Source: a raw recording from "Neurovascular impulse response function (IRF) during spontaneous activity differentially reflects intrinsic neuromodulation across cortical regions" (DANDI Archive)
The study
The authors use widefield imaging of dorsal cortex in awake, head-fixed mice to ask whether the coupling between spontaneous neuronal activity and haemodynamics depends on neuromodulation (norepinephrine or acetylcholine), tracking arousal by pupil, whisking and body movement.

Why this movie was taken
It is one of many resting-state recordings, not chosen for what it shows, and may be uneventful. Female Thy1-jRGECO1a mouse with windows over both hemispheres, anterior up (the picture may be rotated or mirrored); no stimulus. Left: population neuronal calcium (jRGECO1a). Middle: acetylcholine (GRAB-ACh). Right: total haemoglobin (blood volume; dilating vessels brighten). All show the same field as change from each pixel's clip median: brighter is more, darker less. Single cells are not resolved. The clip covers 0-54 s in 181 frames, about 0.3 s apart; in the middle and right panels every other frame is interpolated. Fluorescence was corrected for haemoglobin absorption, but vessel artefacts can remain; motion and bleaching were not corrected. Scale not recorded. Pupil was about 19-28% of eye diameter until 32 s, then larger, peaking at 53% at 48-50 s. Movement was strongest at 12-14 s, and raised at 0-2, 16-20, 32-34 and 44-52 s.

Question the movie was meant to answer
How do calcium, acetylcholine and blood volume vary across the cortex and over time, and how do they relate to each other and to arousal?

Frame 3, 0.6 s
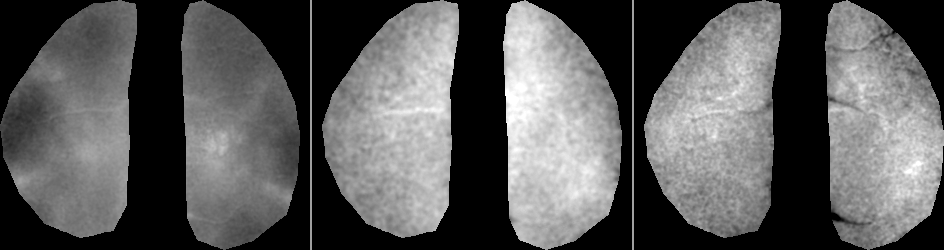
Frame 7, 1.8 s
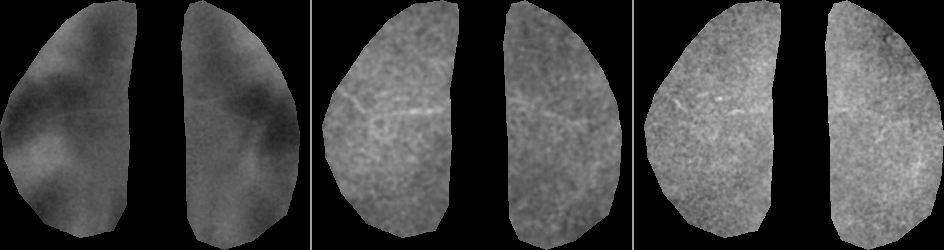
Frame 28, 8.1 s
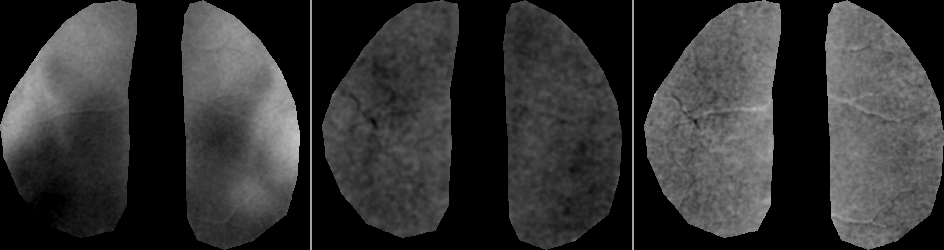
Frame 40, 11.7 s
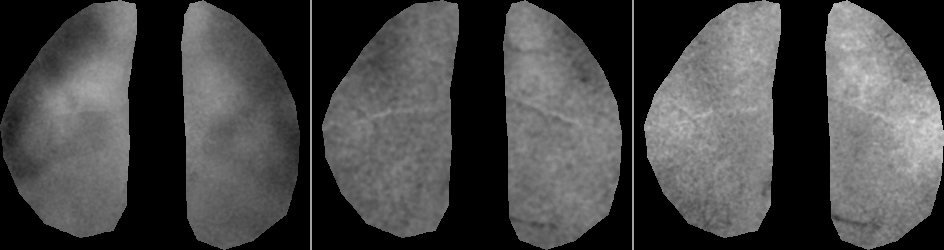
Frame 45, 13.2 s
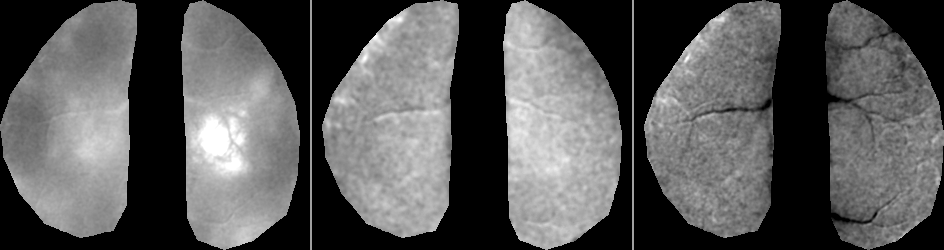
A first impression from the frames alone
A lateral pyramidal territory stays low whenever medial cortex and acetylcholine rise. Seen: a similar lateral patch is low at 0.6, 3.0, 6.0, 13.2, 26.1, 45.6-47.7 and 54.0 s, when much of cortex or GRAB-ACh is raised, often with a weaker mirror patch. It stays low even through the 3 s discharge. Known: acetylcholine and movement can suppress some sensory cortical populations while exciting others. Inference: arousal events may withdraw activity from lateral cortex while recruiting medial cortex, so a whole-cortex mean hides opposite signs. It is unexpected if this is whisker cortex, because acetylcholine followed whisking closely in this clip. Alternatives: loss of the resting lateral bursts, which biases the clip median, or shading from brain tilt, since GRAB-ACh and blood are also relatively low there at 45.6-48.9 s.

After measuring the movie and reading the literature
Lateral cortex rises less in strong arousal
In this clip's three strongest arousal events, the side of the mouse cortex looks dark only beside a much brighter middle, because its calcium rises less rather than falling; in weaker acetylcholine events one side dips, but this did not repeat in other clips.

Tests that could not be run come first: no inert sensor, whisker map, motion correction or source text was available. One test came out against me. In this clip the right lateral region fell from its pre-event level at 11 of 15 GRAB-ACh peaks, mean -0.74 %, P 0.04, and its partial correlation with GRAB after removing medial calcium is -0.18, P 0.03. The left does not agree (6 of 15; partial r +0.09), these are 2 of 18 uncorrected tests, and none of the other four acetylcholine movies shows a significant fall. I leave weak events open.

The claim I keep concerns the three strongest arousal events of this clip. A lateral patch is darker than its surroundings, as the first reader saw, but it rises. Lateral mean calcium is above the clip median in 22 of 22 frames on both sides, and above a pre-event baseline in 6 of 6 hemisphere-events, by +1.4 to +4.3 %. Small pieces do dip: 9 % of left lateral pixels at 33.0 s, 16 % of right at 34.5 s. At 44.4-48 s the means are +2.1 % left, +2.7 % right and +7.5 % medial. The patch looks dark because medial pixels approach or reach display saturation.

In the weaker listed frames the minimum is 2-3 % below median, within the 13th-25th percentile of that pixel's own swings, and its position moves. Medial-up, lateral-down frames number 8 left and 5 right, against about 21 from time-shifted traces, so opposite signs are not a general rule. Calcium-GRAB correlation is positive at every pixel here, though near zero on the right without the long events.

Across five acetylcholine movies the lateral slope on GRAB is below the medial slope in 9 of 9 hemispheres, slightly in other2. Lateral 3-s variability falls with GRAB in 4 of 5. Movement correlations are negative over 14 % of pixels in other5 and 30 % in other2, which weakens any general statement about movement.

The nearest paper opened, PMC10592480, reports limb activation, little net frontal change and loss of resting variance in the same kind of mouse; only the pairing with acetylcholine is left. PMC5883328 reports real barrel hyperpolarisation in running by voltage imaging. Cause and area identity are untested. Tilt or shading may contribute, because the left lateral GRAB rise is also small. That arousal or acetylcholine generally withdraws activity from lateral cortex is not supported.

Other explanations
1. True lateral suppression in weak events, or in this hemisphere (about 12%). For: right fell at 11 of 15 GRAB peaks, P 0.04; partial r -0.18, P 0.03; movement correlation negative over 14 % of pixels in other5 and 30 % in other2; barrel hyperpolarisation in voltage imaging (PMC5883328). Against: 2 of 18 uncorrected tests, left side does not agree, 0 of 4 other movies.

2. Suppression hidden by light scattered from the medial focus (about 7%). Regressing out medial calcium leaves lateral partial r positive in 8 of 9 hemispheres, which argues against it but is not an optical test.

3. Clip-median bias from lost resting bursts. Bursts do disappear, but mean minus median is -0.37 (left) and +0.14 % (right), and a pre-event baseline keeps the positive sign in 6 of 6.

4. Tilt, focus or haemoglobin shading (may contribute). For: the left lateral GRAB rise is smaller too (+0.93 against +4.08 % at 44.4-47.7 s), and motion was not corrected. Against: lateral HbT changed only -0.09 and +0.43 uM then, and lower slope repeats in other movies. An inert sensor is needed.

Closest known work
Nearest opened: PMC10592480 (passages). Widefield Thy1-jRGECO1a in awake mice: forepaw and hindpaw regions rise strongly in locomotion, anterior lateral frontal regions show minimal net change and lose resting variance; strong resting activity also noted in lateral somatosensory cortex. Same: graded activation and variance loss. Differs: no acetylcholine sensor, wheel locomotion, frontal emphasis. Left as new: only the pairing with GRAB-ACh.

PMC5883328 (opened, passages): voltage imaging; running correlates positively in limb sensorimotor and negatively in barrel cortex. Same geography; differs as an absolute sign reversal, not seen here in strong events.

PMC6565743 (opened, passages): barrel-cortex calcium rises with running; only 3-8 % of cells rise at whisking onset alone.

PMC7758730 (opened, passages): engagement lowers 3-6 Hz power globally, strongest in somatomotor cortex; faster band, in a task.

PMC10238096 (search abstract only): cholinergic axons track arousal across dorsal cortex.

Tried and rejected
Tests needed and not possible here: inert fluorophore, whisker mapping, motion correction, more runs of this mouse, an optical scatter test.

My first per-movie patches were the lowest-r lateral pixels, a biased choice; a check replaced them with regions fixed by geometry. The variability test still uses those patches (main and NE patches were set by eye) and fails in other2 (r -0.16, +0.13). Lags at rest: right r -0.04 to 0.16; left 0.26 at zero and -0.19 at +1.5 s; no null run, so no delayed suppression claimed. Global-mean subtraction was rejected as evidence, since it forces negative regions. NE movie: calcium-GRAB r negative everywhere but calcium-movement positive; sensor drift or blood not separated; its lateral SD does not fall with global calcium (r +0.41, +0.17).

Projection and excerpting: frames are not projections, but calcium keeps every third 10-Hz frame, GRAB is half interpolated, the median is clip-specific, display limits clip bright medial pixels, and the first reader saw selected stills. The median and display can create the dark look; they do not explain the pre-event-baselined rises.

